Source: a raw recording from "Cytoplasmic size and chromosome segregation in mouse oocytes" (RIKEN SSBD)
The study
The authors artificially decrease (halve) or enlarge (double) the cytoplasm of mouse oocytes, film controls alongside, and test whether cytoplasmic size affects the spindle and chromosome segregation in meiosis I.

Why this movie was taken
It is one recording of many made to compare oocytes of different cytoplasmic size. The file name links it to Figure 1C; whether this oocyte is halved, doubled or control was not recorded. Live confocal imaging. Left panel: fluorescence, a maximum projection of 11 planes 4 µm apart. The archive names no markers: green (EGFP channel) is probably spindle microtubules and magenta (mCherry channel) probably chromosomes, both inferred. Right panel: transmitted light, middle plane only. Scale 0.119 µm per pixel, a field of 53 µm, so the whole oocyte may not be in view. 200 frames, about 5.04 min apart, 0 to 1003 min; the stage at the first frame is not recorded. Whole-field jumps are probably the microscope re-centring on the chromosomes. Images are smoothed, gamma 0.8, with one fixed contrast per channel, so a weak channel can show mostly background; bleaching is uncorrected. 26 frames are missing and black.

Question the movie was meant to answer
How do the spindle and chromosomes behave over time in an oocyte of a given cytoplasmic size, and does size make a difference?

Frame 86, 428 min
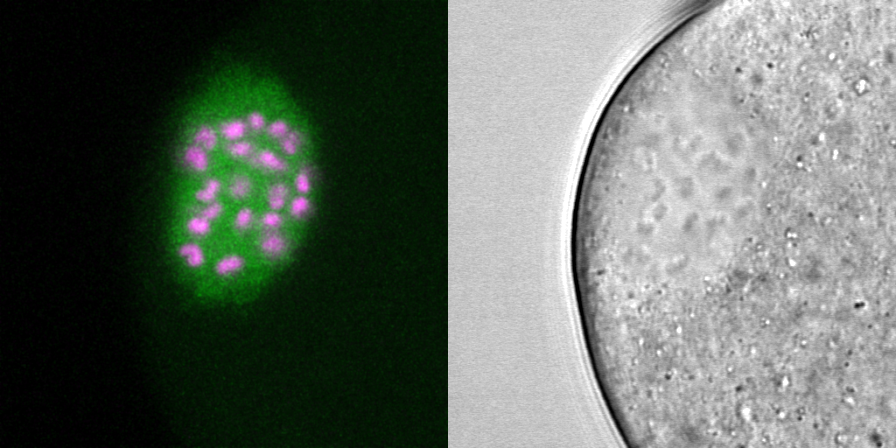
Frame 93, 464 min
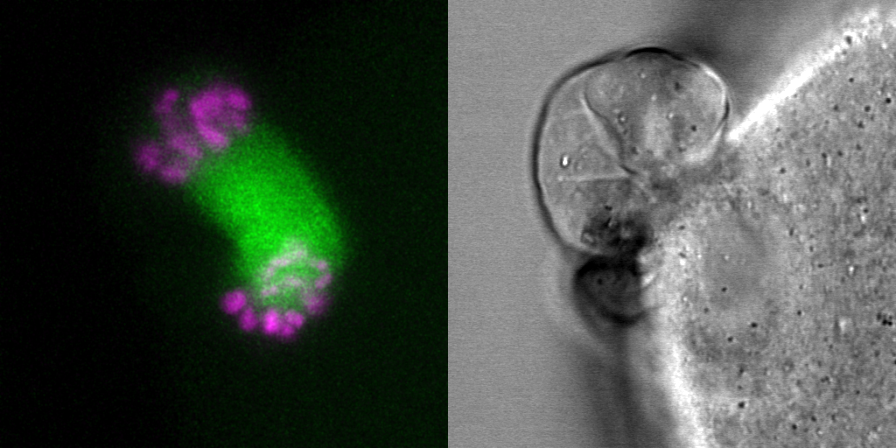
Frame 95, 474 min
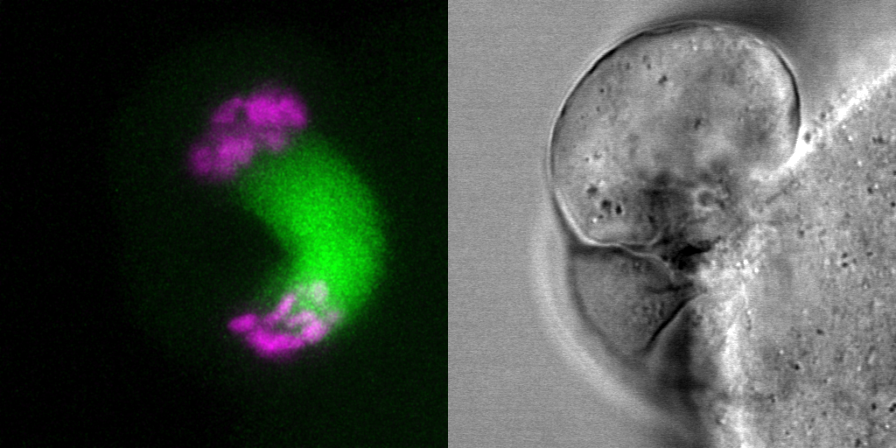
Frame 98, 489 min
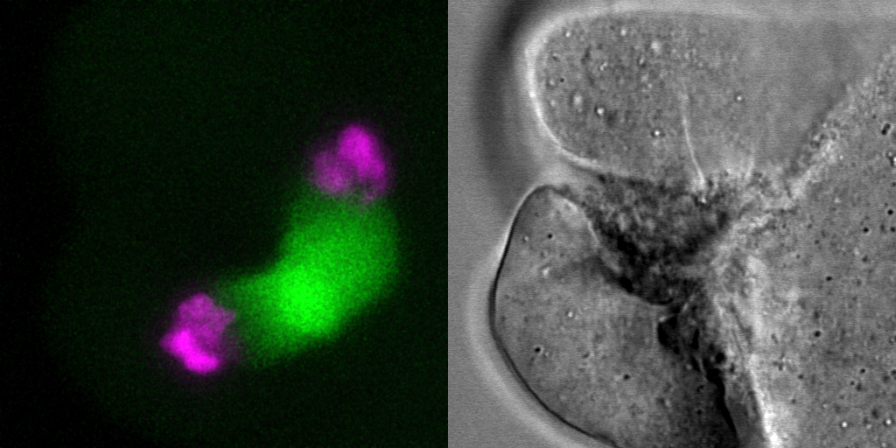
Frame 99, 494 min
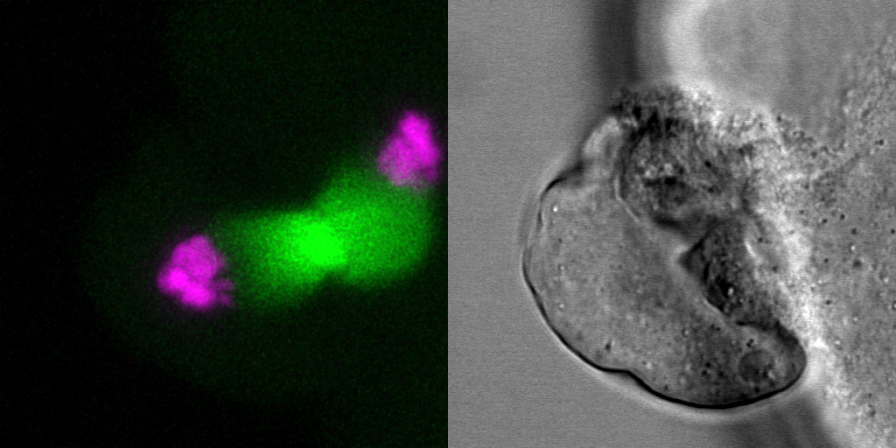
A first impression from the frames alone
The separation axis appears in the image plane within about 10 min of an apparently face-on plate, implying fast spindle rotation or a wrong reading of the plate. At 428-438 min about 20 bivalents are spread over an oval area, which the notes read as a plate seen nearly face-on. Homologues of such a plate should part mainly along the viewing direction. Instead the sets are about 12 µm apart laterally at 449 min and 19 µm at 454 min, along an axis turned from the earlier long axis of the microtubule profile. Either the spindle swung quickly at anaphase onset, probably driven by the cortex, or the plate was already steeply tilted, or the bivalents formed a broad unaligned array when anaphase began. The third case would matter for checkpoint stringency in oocytes of different size.

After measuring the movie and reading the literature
Spindle seen end-on swings as egg divides
In one mouse egg, chromosomes that looked like a nearly face-on plate parted sideways within minutes, most likely because the spindle was tilted towards the viewer and turned as the polar body formed, a kind of movement already described.

The decisive measurement, the spindle axis in three dimensions, cannot be made: only maximum projections are available. A projection hides depth, so it alone can make a tilted plate look face-on and make a set of chromosomes seem to jump sideways.

What is seen, in one oocyte, is clear. At 438 min about 20 paired chromosomes fill an oval of 20 x 16 um. At 444 min they have split, with peaks rising from 20 to 35 in an outline of the same size. At 449 and 454 min the two sets are 13.2 and 18.2 um apart, at 119 and 125 deg, while the microtubule profile had lain at about 80 deg. No frame is missing there.

I favour a spindle near the cortex, tilted steeply towards the viewer, that lengthens and turns (65%). The separated sets remain broad at 454 min, as tilted discs would, unlike in L49, and the projected axis keeps turning to 9 deg by 509 min. L49 shows such a turn directly: its spindle goes from 84-89 deg off the cortex normal to 8 deg in one 5-min interval while its position about the cell centre barely changes, so that cell did not simply roll.

Several measurements go against certainty. The cortex-referenced turn is shown in 1 of 3 other movies: L13 moved away from the normal and L28 had no net turn, with poor outline fits after protrusion. L13, also near edge-on, has sets no farther apart than here, so the short distance does not prove tilt, and set shape is not a clean gauge. The transmitted focus test scores an edge-on plate as highly as this one, so it cannot show a face-on plate. Elongation of a fixed, tilted spindle therefore keeps 25%.

The face-on-then-lateral picture recurs in 1 of 3 movies (L28); the projected axis turns in 3 of 3. Anaphase from an unaligned array is less likely (7%): the sets part compactly without visible laggards. Cortical drive is untested; a protrusion appears in the same frame as lateral separation, no more.

The movement is known. PMC6168559, opened, cites earlier work in which a parallel MI spindle rotates through 90 deg after anaphase, and describes non-perpendicular spindles; PMC3179692 describes the MII equivalent. Nothing new remains beyond further examples. The source paper's full text was not reached; its abstract does not mention rotation.

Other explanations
1) Fixed steep tilt with elongation alone up to 454 min, no swing: about 25%. For: it produces lateral sets from an apparently face-on plate, and the earlier microtubule axis is a poor guide in a tilted projection. Against: later turning, and the direct L49 turn (1 movie). 2) Broad unaligned array with the axis in the plane: about 7%. For: chromosomes span 20 um of a 25-28 um profile lying at about 80 deg; the abstract links large cytoplasm to anaphase with misaligned chromosomes; the focus test does not exclude it. Against: sets part compactly without visible laggards and not along 80 deg. A few misaligned bivalents cannot be excluded. 3) Whole-oocyte roll: about 3% as the main cause. Spindle position about the cell centre was steady up to 444 min (160-164 deg), but fits at 449-454 min are unreliable (inliers 0.54, 0.70), so a contribution cannot be excluded. 4) Missing frames, jumps or scaling: rejected.

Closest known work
Nearest opened: PMC6168559 (passages), mouse MI: cites earlier findings (its ref. 16, Elbaz 2010, not opened) of an MI spindle parallel to the cortex that rotates through 90 deg following anaphase, and says opinions differ; reports protrusion in anaphase and never before (20 of 20), most spindles perpendicular at onset, some not. Same: MI, protrusion with anaphase, non-perpendicular spindles. Differs: no size manipulation; size and migration measured only in horizontal spindles. PMC3179692 (opened, passages): MII rotation by cap protrusion and a unilateral furrow; different division. PMC8448345 (opened, passages): MII rotation by RhoA and Cdc42 forces. PMC3690527 (opened, passages): two cortical protrusions in MII, like the two lobes here. PMC7341875 (opened, passages): MI anaphase spindles about 33.4 um long at 10 min, horizontal only. Left as new: no phenomenon; only examples in a size-manipulation dataset whose classes are unrecorded.

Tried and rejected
Matching bivalents at 438 min to daughters at 444 min: 14 of 25 peaks matched (3.25 um; null maximum 12), but it failed on L49 and gave wrong distances on synthetic data. Focus test: above its null in 24 of 24 frames from 44 to 88, scattered arrays included, and as high in edge-on L49, so not evidence of a face-on plate; a check's thresholded version shares the fault (L28 scattered 0.65-0.75, face-on 0.65-0.89). A 45-50 deg tilt estimate from L49 distances, made in my first draft, is withdrawn because L13 contradicts it. Bivalent length: 2.8-2.9 um at 428-438 min against mostly 3.0-3.7 before 323 min, too small to decide. Plate axis ratio: needs plate thickness.

